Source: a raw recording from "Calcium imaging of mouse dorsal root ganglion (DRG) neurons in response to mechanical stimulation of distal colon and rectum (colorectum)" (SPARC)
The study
Mouse colorectum, spinal nerves and dorsal root ganglia (DRGs, T12 to S1) are kept alive ex vivo, still connected, in 32–34°C Krebs solution. The collection was made to characterize how colorectal sensory neurons respond to chemical stimuli (acidic hypertonic solution, inflammatory soup) and where they lie in the ganglia; mechanical stimuli, distension and mucosal shear, came first.

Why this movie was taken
It is one of many recordings: the L6 DRG of mouse 20200923 (saline group) during graded colorectal distension (15 to 60 mmHg, read from the file name). "Lyr2" probably means a second focal layer. VGLUT2-Cre sensory neurons express GCaMP6f, brighter when calcium rises; only a small share of a ganglion's neurons serve the colon. Left: widefield fluorescence, reduced in size. Right: same field, aligned, each spot's rise over baseline relative to its surroundings (black none, white 8%), lightly smoothed. It hides field-wide changes; movement, focus shifts or debris can light it up, and rings or crescents are probably dust. One frame in 7 of 1225 was kept (175), so brief events can be missed. Complete recordings last about 30–35 s; frame times, stimulus onsets and scale are not recorded.

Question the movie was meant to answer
Do any neurons in this ganglion change calcium during colorectal distension, and if so which, when and for how long?

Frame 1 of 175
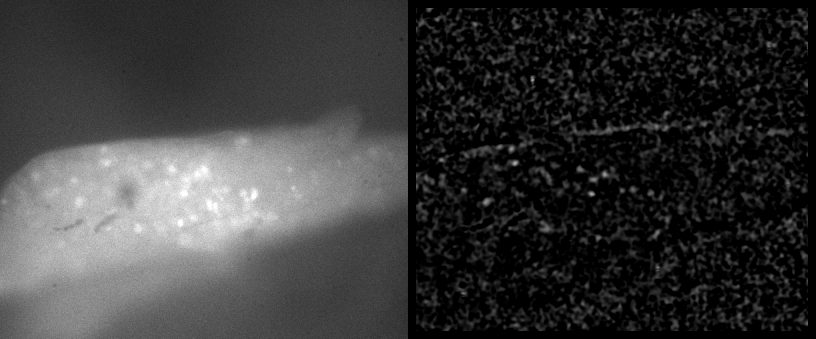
The L6 dorsal root ganglion holds cell bodies of sensory neurons whose axons run out to the pelvic organs, including the colorectum, and centrally to the spinal cord. When the colorectum is stretched, mechanosensitive endings in its wall depolarise and fire. Spikes that invade the soma open voltage-gated calcium channels, and GCaMP6f brightens within a fraction of a second, then fades over a second or so as calcium is cleared. Graded distension therefore tests which somata belong to colorectal afferents and what pressure recruits them; low-threshold afferents should join early and high-threshold, probably nociceptive, ones later. Most neurons here serve other targets and should stay quiet.

For now the ganglion looks at rest. Dozens of round somata stand out against a diffuse glow from out-of-focus cells and axons, clustered mid-ganglion and thinning toward the tapering end, probably where the nerve or root joins. Their steady brightness need not mean firing, since it also reflects GCaMP6f amount, resting calcium and depth. A few soma-sized spots sit weakly above baseline, but the ganglion's border does too, so slight movement or focus drift could explain them; spontaneous activity cannot be excluded. No clear distension response is present yet.

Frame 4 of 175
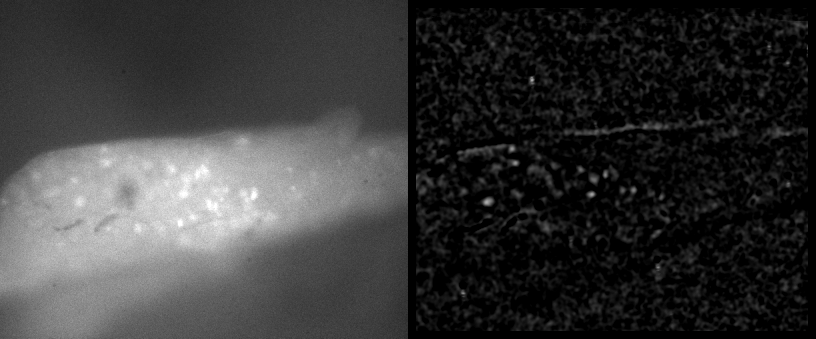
The L6 neurons stay essentially as they were, and no soma shows a convincing new calcium rise. If this is a complete recording, about half a second has passed, long enough for GCaMP6f to brighten had a neuron begun a burst of spikes. The same few somata remain slightly above baseline, the clearest being a single cell toward the blunt end of the ganglion, with weaker ones in the central cluster. They look sharper mainly because the surrounding noise has dropped, not because they brightened step by step.

Their steadiness argues against isolated spikes, whose signals should rise and decay. The ganglion's upper border and the margins of the dark streaks, possibly small vessels, stay lit alongside them, which strengthens the earlier suspicion that the tissue sits slightly displaced or refocused relative to its baseline. Sustained firing or slowly falling calcium in the clearest soma remains possible. Nothing yet identifies a distension-sensitive colorectal afferent.

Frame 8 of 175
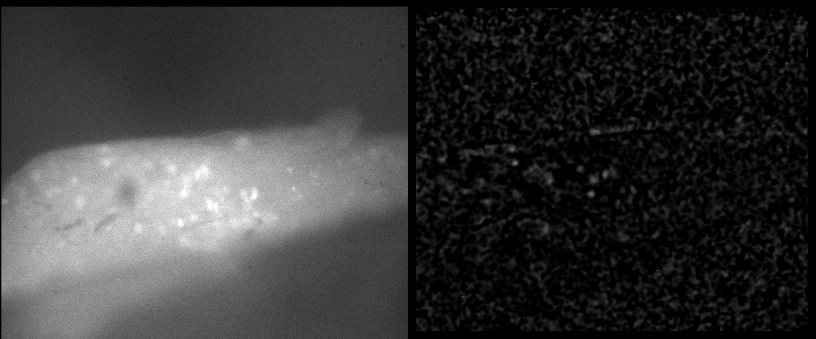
The ganglion has just begun to move away from its starting position, and no L6 neuron has clearly begun to fire. It lies still at first, then shifts abruptly over the last two sampled frames, about 0.4 s if the recording is complete. The soma near the blunt end, the clearest candidate before, holds its signal while the tissue is still and dims as the tissue moves. Its fading would also suit GCaMP6f decay after firing stops.

However, the ganglion's upper border, which contains no single firing cell, and several central somata weaken over the same frames, as do specks in the bath. This shared fading favours displacement, since unrelated afferents need not stop firing together. The steady glow of these few somata was therefore probably a matter of position and focus, not sustained firing.

An abrupt pull like this could come through the nerve as the colorectum is stretched, so whether neurons now begin to fire is informative.

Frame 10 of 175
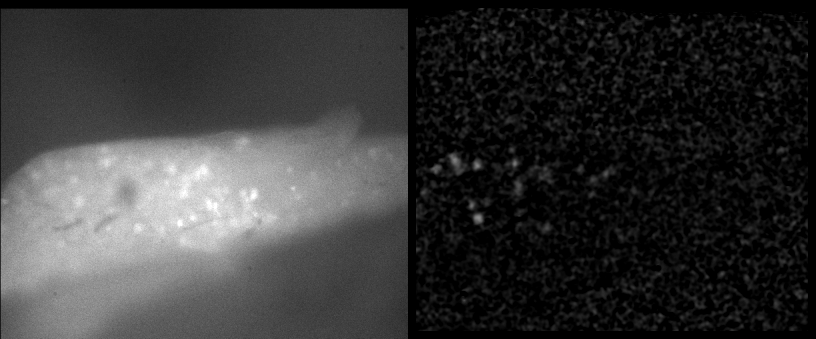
Several L6 somata toward the blunt end are starting a calcium rise together, the first onset in this recording. One soma low in the group, just above a dark streak, brightens faintly first. By the end it is clear, and four patches below the upper border, one elongated, have joined it, with the soma nearest the blunt tip appearing too. That takes roughly 0.4 s if the recording is complete, a pace that fits GCaMP6f reporting new spikes. Near-simultaneous onset in scattered cells suits a shared drive, such as stretch recruiting low-threshold afferents.

The ganglion's shift is essentially finished while these cells keep brightening, and its border stays dim, so displacement does not simply explain them. A few central somata dim instead, as they would if the ganglion tilted slightly in focus. The onset follows the start of the shift by only about two or three sampled frames. That fits one event, probably distension, that both tugs the ganglion and excites the endings. Signals that decay separately would favour firing.

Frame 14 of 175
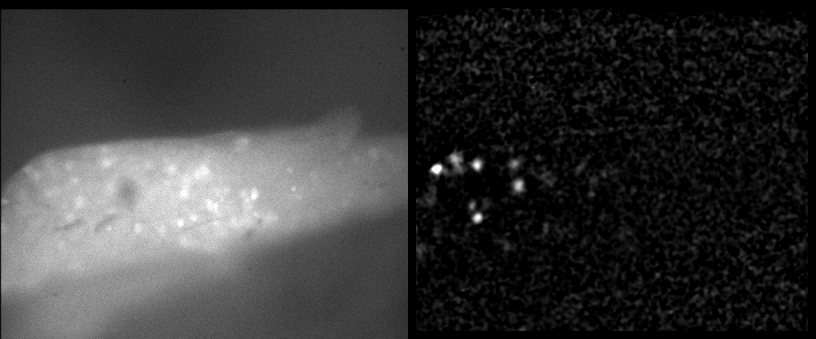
A small group of L6 neurons toward the blunt end is now in a strong, probably spike-driven calcium rise, which strengthens the case for firing over displacement. About half a dozen somata brighten, mostly over the first two sampled frames (about 0.4 s if the recording is complete), then largely hold. Their time courses differ: the soma nearest the blunt tip starts weak, overtakes the early lower cell and passes the top of the 8% scale, while a diffuse patch beside it levels off lower and the soma above the elongated one barely gains. The elongated patch condenses into one soma.

The ganglion now holds still in its shifted position, so this rise is not motion. The central cluster stays near baseline and the border stays dark, as a selective response would predict.

The plateau suggests continued spiking offsetting calcium clearance, but it is still too short to be sure. These are good candidates for colorectal afferents excited by whatever pulled the ganglion. If that was the first, gentlest distension step, they are low-threshold, though no pressure record confirms it.

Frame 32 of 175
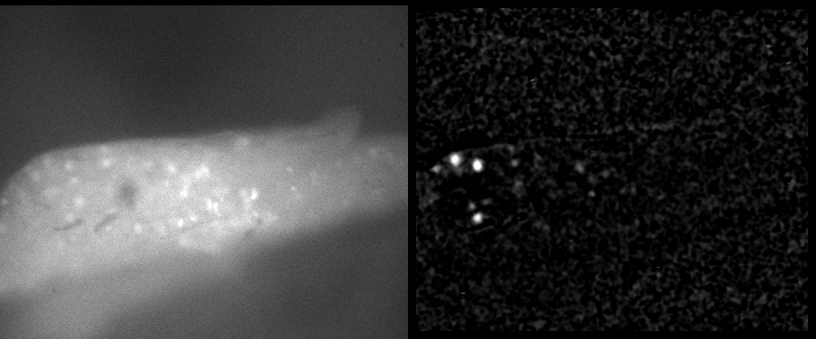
The responding L6 neurons are separating into sustained and fading groups, as expected of afferents with different adaptation to a shared, held stimulus. Over roughly 3–3.5 s, if the recording is complete, the early lower cell and one soma below the upper border stay near the top of the scale. That outlasts the GCaMP6f decay expected after a brief burst, so they are probably still firing, though saturation hides modest changes. The soma nearest the blunt tip instead fades gradually to below half scale, and the one condensed from the elongated patch falls early, flickers, then weakens. Slowing spikes would let calcium clearance win. The diffuse patch beside the tip soma grows into a bright, compact soma, suggesting delayed recruitment or accumulating calcium. A soma below the dark streaks glows faintly.

The ganglion holds its shifted position until the last frame, then springs back part of the way and its border reappears. The shift therefore lasted about 4–5 s. The published version of this preparation steps pressure in 5 s holds [PMC6513768], so a single distension step is a good match.

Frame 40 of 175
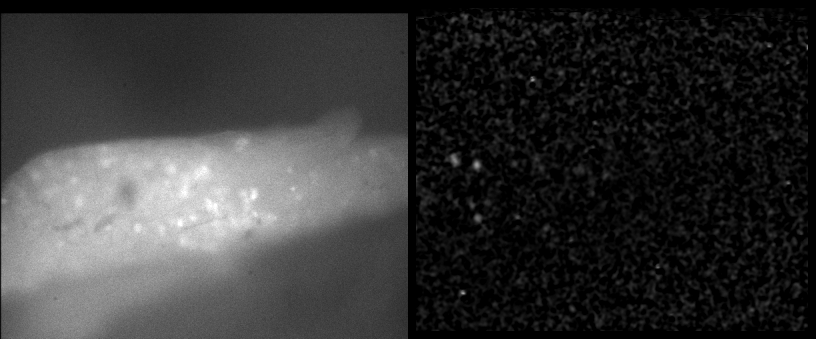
The sustained L6 neurons are now giving up their calcium, so their firing has probably slowed or stopped. The recently recruited soma beside the tip and the early lower cell dim first. The soma below the upper border stays near the top of the scale for another two or three sampled frames, then drops too. All three end well below half of their plateau, about 1.5 s later if the recording is complete, a pace GCaMP6f decay and calcium clearance could produce after spiking falls.

The ganglion had just sprung back and now lies still while they dim, with its border lit, so movement does not explain the fading. Decline in all three within about a second of that return suggests that a shared drive was withdrawn, most likely pressure release, rather than each cell adapting independently. The response lasted roughly 5–6 s.

In the last frame the ganglion is abruptly pulled away again, and its border and weak central somata vanish. If the pull marks distension, a second step has just begun, and another calcium rise in the same cells should follow.

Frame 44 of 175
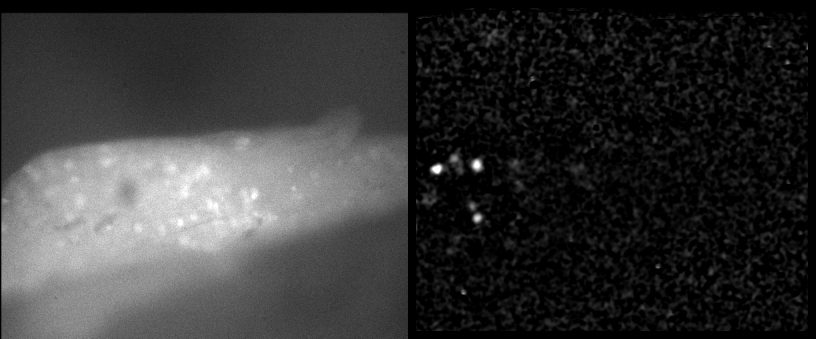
Several of the L6 neurons that had just dimmed are firing again, within about one sampled frame of the ganglion's second abrupt pull. A soma at the blunt tip, the cell that faded during the first response, goes from a faint remnant to the top of the scale in about 0.7–0.8 s if the recording is complete. The soma below the upper border and the lower cell climb from weak signals at about the same time, the lower one less strongly. A progressive rise like this suits GCaMP6f integrating a train of spikes.

The soma just above the lower cell regains its modest first-response level, while the elongated patch and the tip's neighbour recover little, so re-recruitment is uneven. The ganglion is still in its new position and its border and central cluster stay near baseline, making movement a poor explanation for the continuing rise.

The pause between the two pulls was about 1.5 s. That fits pressure released and reapplied, probably at a higher step; a spontaneous contraction is a less economical explanation for two matching pull-and-fire sequences.

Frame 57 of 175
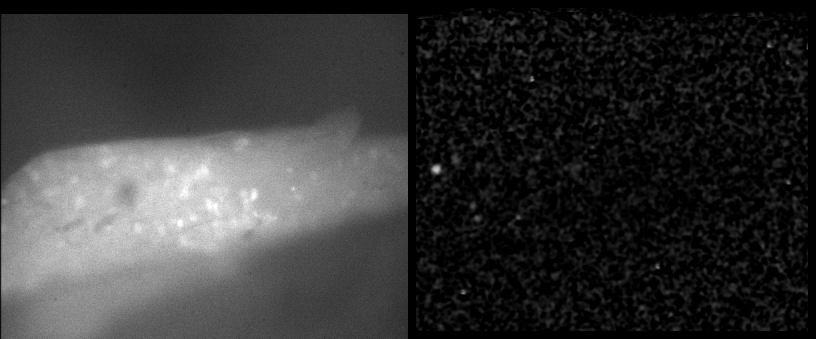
The re-excited L6 neurons are already losing calcium although the ganglion stays fully pulled, so the second bout is fading by adaptation rather than by release of the stimulus. The soma below the upper border holds for a couple of sampled frames, drops steeply, and is nearly lost after about 2–2.5 s if the recording is complete. The lower cell fades more evenly, while the blunt-tip soma stays near the top of the scale longest and only then dims, still clearly active. Such smooth declines suit GCaMP6f decay and calcium clearance after spiking slows.

The order differs from the first response, when the tip cell faded early and the soma below the border outlasted it. The tip cell may now fire longer relative to its neighbours. The ganglion's border and central cluster stay quiet, arguing against movement.

If the held pull reports held, higher pressure, then cells that fired throughout the first step now respond only briefly. Desensitised endings would explain that; a slightly different focus could add to the loss but would not produce the separate time courses.

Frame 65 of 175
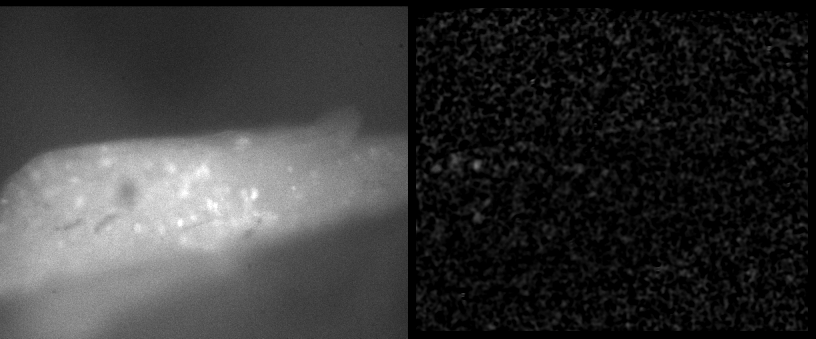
Different L6 neurons near the blunt end are probably firing again in turn while the tip soma clears its calcium and the ganglion remains pulled. The tip soma is still bright at first, then fades steadily to a weak signal over about 1.5 s if the recording is complete. Meanwhile the soma below the upper border, which had almost faded, climbs back to about half scale within roughly half a second. The tip's neighbour and, more faintly, the elongated patch brighten over the same few frames or one later. The lower cell stays weak throughout.

Rises and falls in opposite directions among neighbours are hard to explain by displacement, and the ganglion does not move until the last frame.

Staggered, small bouts under a steady pull best fit independent, irregular firing of partly adapted endings during sustained stretch. A contraction crossing separate receptive fields is possible. It is less likely if the bath contained nifedipine, as in the published version of this preparation [PMC6513768]; nifedipine has been used to paralyse colonic muscle [PMC3791392].

At the end the ganglion springs back, about 5 s after this pull began, as if pressure had been released.

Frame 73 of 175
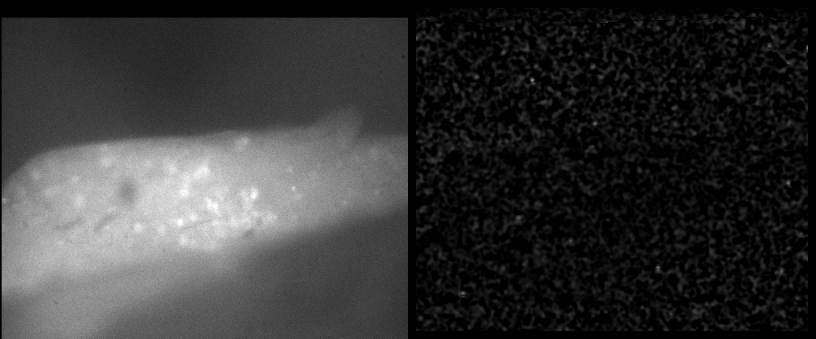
The responding L6 neurons are falling quiet together after the ganglion's return, so the staggered firing of the last note has probably stopped. The soma below the upper border, the brightest at first, loses about a quarter of its signal within one or two sampled frames, lingers, then fades. The tip soma and its neighbour sink into the border's glow, and the lower cell declines smoothly. After about 1.3 s, if the recording is complete, none stands clearly above the noise, a pace GCaMP6f decay and calcium clearance could produce without new spikes.

The ganglion's upper border and several central somata light up weakly as long as the tissue lies near its resting position, then vanish when it is pulled again in the last frame. Those shared signals are displacement, not recruitment. The responders' decline begins while the tissue is still and is probably real; the very last loss may be partly repositioning.

A common silence after the return fits withdrawn pressure ending the shared drive, as it did after the first response. The new pull, the third, should bring another calcium rise if it too is a distension step.

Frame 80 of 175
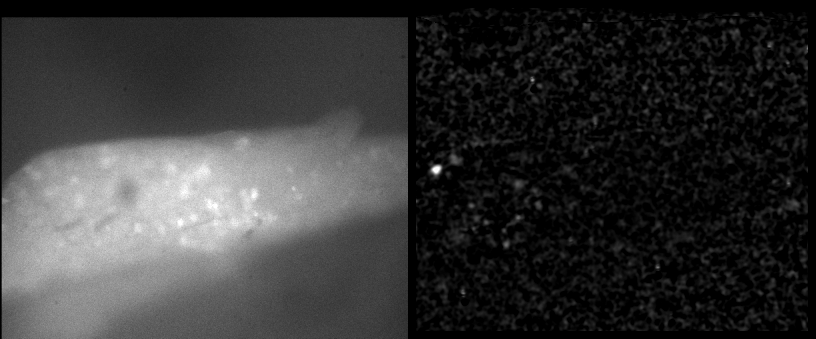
The blunt-tip neuron has fired again, within a frame or two of the ganglion's third pull, and this time it dominates the response. Its soma goes from faint to the top of the 8% scale in about 0.7 s if the recording is complete, and holds there for roughly another half second. This repeats the progressive rise of its earlier bouts, as GCaMP6f would report a spike train.

Its former partners join only weakly. The soma below the upper border and the elongated patch rise with it to about a quarter of the scale, the lower cell to a little more, and the first of these is already fading by the end. A diffuse neighbour just inside the tip and a soma below the dark streaks brighten later, as the plateau holds. The ganglion's border and streak margins also glow, but they stay level, so displacement explains those and not these rises.

Three pulls, each followed at once by firing in the same cell, make distension by far the likeliest drive. The shrinking share of the other cells suggests that their endings have desensitised; the defocus seen with the pull could hide only part of their signal.

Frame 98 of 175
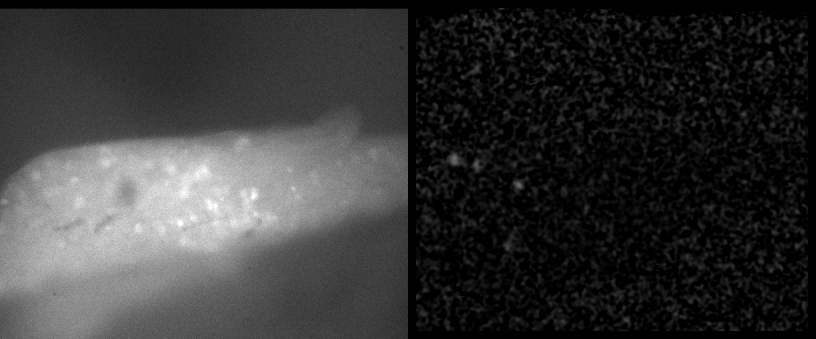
The blunt-tip neuron has adapted and cleared its calcium while the ganglion was still held in its pulled position, and a different set of L6 neurons lights up as the tissue returns. The tip soma fades smoothly from near the top of the scale to almost nothing over about 2.5–3 s if the recording is complete, as GCaMP6f would if spiking slowed and then stopped. The ganglion's border stays lit and the tissue still, so displacement does not explain the loss. Adaptation during a held stretch does. The neighbour inside the tip and the elongated patch flicker weakly meanwhile, probably with a few spikes.

In the last two frames the ganglion springs back after a hold of about 4–5 s. That neighbour, the soma below the upper border and the elongated one now stand out moderately, with a fainter soma below the dark streaks. The tip and lower cells do not.

These cells could be discharging as pressure is released, or calcium already in them could be uncovered as they come back into focus. Their smooth loss with the tissue at rest would at least show that the calcium is real.

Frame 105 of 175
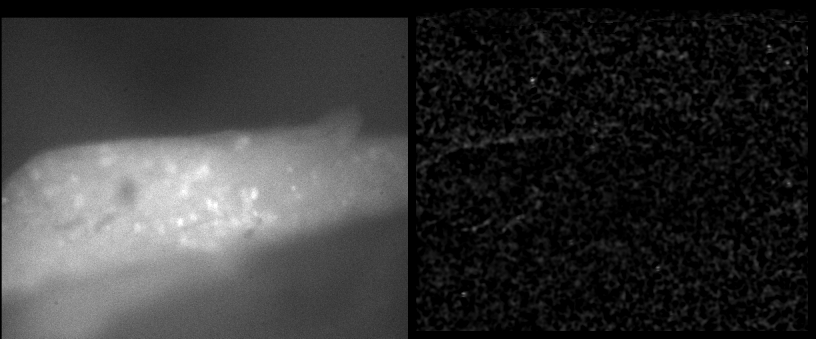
The second set of L6 neurons drops back to baseline while the ganglion lies near its resting position, so their brief brightening was at most a short burst. The neighbour inside the tip, the soma below the upper border and the elongated one stay up for a sampled frame or two, then fade together. They are nearly lost after about 1 s if the recording is complete, a pace that fits GCaMP6f after a few spikes. The tip cell and the lower cell stay close to baseline.

The tissue hardly moves during this decline, which favours real calcium clearance over a change of focus. It does not show when the calcium entered: a discharge on release and residual calcium uncovered by the return both remain possible.

In the last frame the border and streak margins light up as the ganglion is pulled away for the fourth time, while no soma does yet. It had rested for about 1.5 s, as between the earlier pulls. Each earlier pull was followed within a few frames by firing, so the tip cell is the one to watch.

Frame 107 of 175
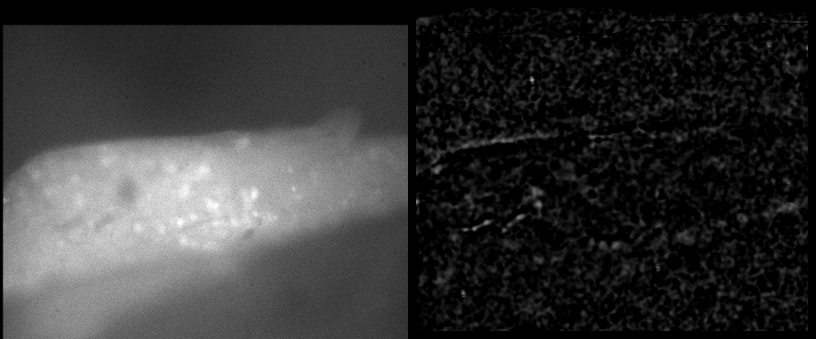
The blunt-tip neuron is starting to fire again as the ganglion is pulled away for the fourth time, further than before. A small spot at the blunt tip, where this soma lies, is faint in the first frame and about a third of full scale in the second. It appears about one sampled frame (0.2 s if the recording is complete) after the pull began, as it did after the previous two. The soma above the lower cell and, less clearly, the one below the upper border begin to rise too.

Most other change is displacement with a change in focus. The upper border and the margins of the dark streaks brighten together, and so does the edge of the dark round spot, possibly a vessel or pigment, where no soma is evident. Dark structures filling in while somata look softer suggests defocus, not calcium entry. Faint patches along the lower central cluster fit the same cause.

A larger pull would suit a higher pressure step, with the distended colorectum tugging more on its nerve. The tip neuron's threshold must have been passed again; whether it fires more strongly will show how it encodes pressure.

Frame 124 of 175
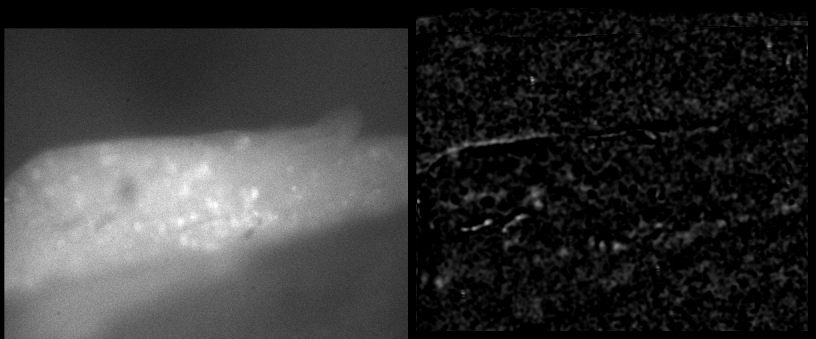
The blunt-tip neuron fires for the fourth time, then adapts while the ganglion remains strongly pulled. Its soma nears the top of the scale within about 0.5–0.6 s, if the recording is complete, then fades steadily and is lost in the border's glow after roughly 2 s more. The rise and smooth decay fit GCaMP6f reporting a short spike train followed by calcium clearance. The ganglion's border and streak margins stay lit throughout, so displacement does not explain the cell's rise or its loss.

The other responders add little: the soma above the lower cell reaches about a quarter of the scale early, and the soma below the upper border and its neighbour flicker below that. The lower cell is all but silent.

This is the tip cell's weakest and shortest bout although the pull is the largest. If the pull tracks pressure, the cell is signalling mainly the onset of stretch and losing responsiveness with repetition rather than encoding pressure in its firing, although defocus dims it somewhat. Spontaneous bursting is unlikely to fall just after the start of every pull.

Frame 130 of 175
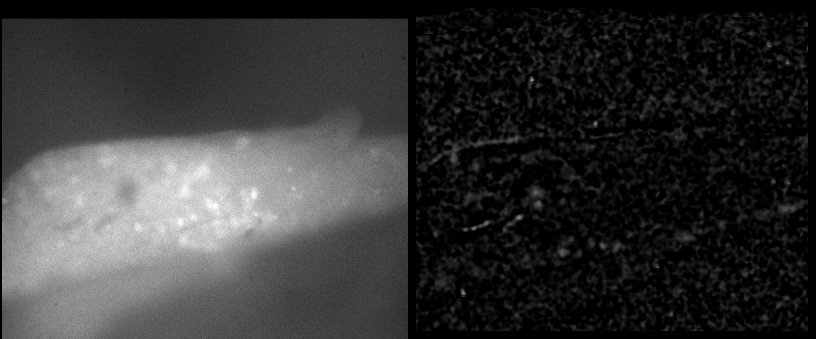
The L6 ganglion is springing back from its fourth pull, while the candidate colorectal afferents stay nearly quiet after the tip neuron's brief bout. For about 0.8 s, if the recording is complete, the upper border and streak margins stay lit and the tissue holds its position. In the last frame it moves sharply back, and border, streaks and several patches in the lower central cluster weaken together. Such shared loss is best explained by position and focus, not by calcium clearance in many neurons at once. A pair of mid-ganglion spots beside the streaks holds, then softens with the rest, so it too is displacement.

Two faint spots appear just inside the border at the blunt end as the border dims: the tip's neighbour and the soma below the upper border. The tip neuron itself is dark. They could be starting to fire on release, or be uncovered as the tissue returns to focus.

The pull had again lasted about 4–5 s. If it was a pressure step, the colorectum has just been emptied.

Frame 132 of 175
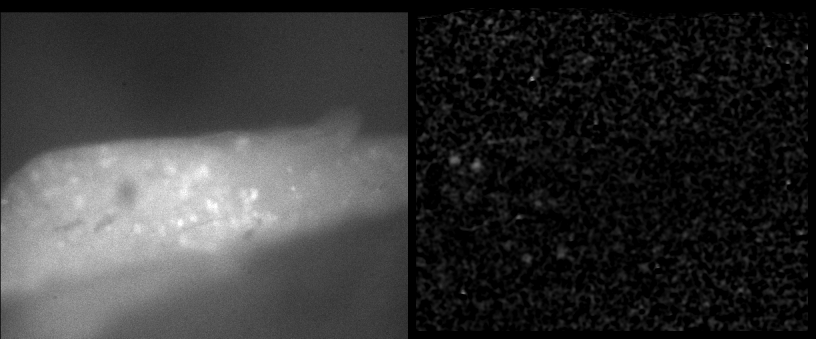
Two neighbouring L6 neurons just inside the border at the blunt end, the tip's neighbour and the soma below the upper border, brighten as the ganglion springs back. They were faint one frame before. They become compact and moderately bright within one or two sampled frames, 0.2–0.4 s if the recording is complete, then roughly hold, as GCaMP6f would report a few spikes in each. The tip and lower cells stay dark; patches below the dark streaks glow faintly.

The upper border, streak margins and mid-ganglion spots fade over the same frames, so the brightening is selective, but it coincides exactly with the return of focus. The same two cells lit up when the previous pull ended. A repeated association with release suggests either a short discharge as the stretched wall recoils, or remaining calcium that the pulled, defocused position had hidden. If they clear smoothly now that the tissue is settling, the calcium at least was real.

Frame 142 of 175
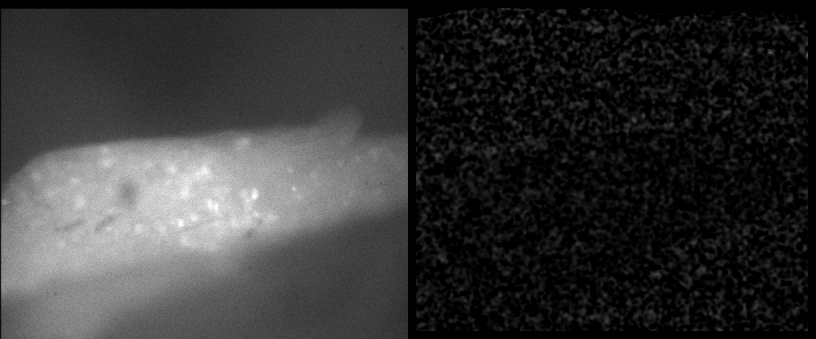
The pair of L6 neurons near the blunt end did not go on to sustained firing, so what lit them on the ganglion's return was at most a brief burst. The soma nearer the tip fades steadily over about 1 s, if the recording is complete. Its neighbour, the one below the upper border, fades more slowly and lingers near the noise. GCaMP6f could decay this way after a few spikes, with the second cell starting from more calcium or firing slightly longer. The faint patches below the streaks disappear over the same period.

The ganglion is still creeping back toward its resting position and the last trace of its border weakens, so part of the dimming may be refocusing. Both cells had also faded within about a second after the previous return, which supports calcium clearance once the drive is withdrawn.

For roughly the last second no soma, including the tip neuron, stands clearly above the noise. That is a pause at least; earlier silences ended when the ganglion was pulled again.

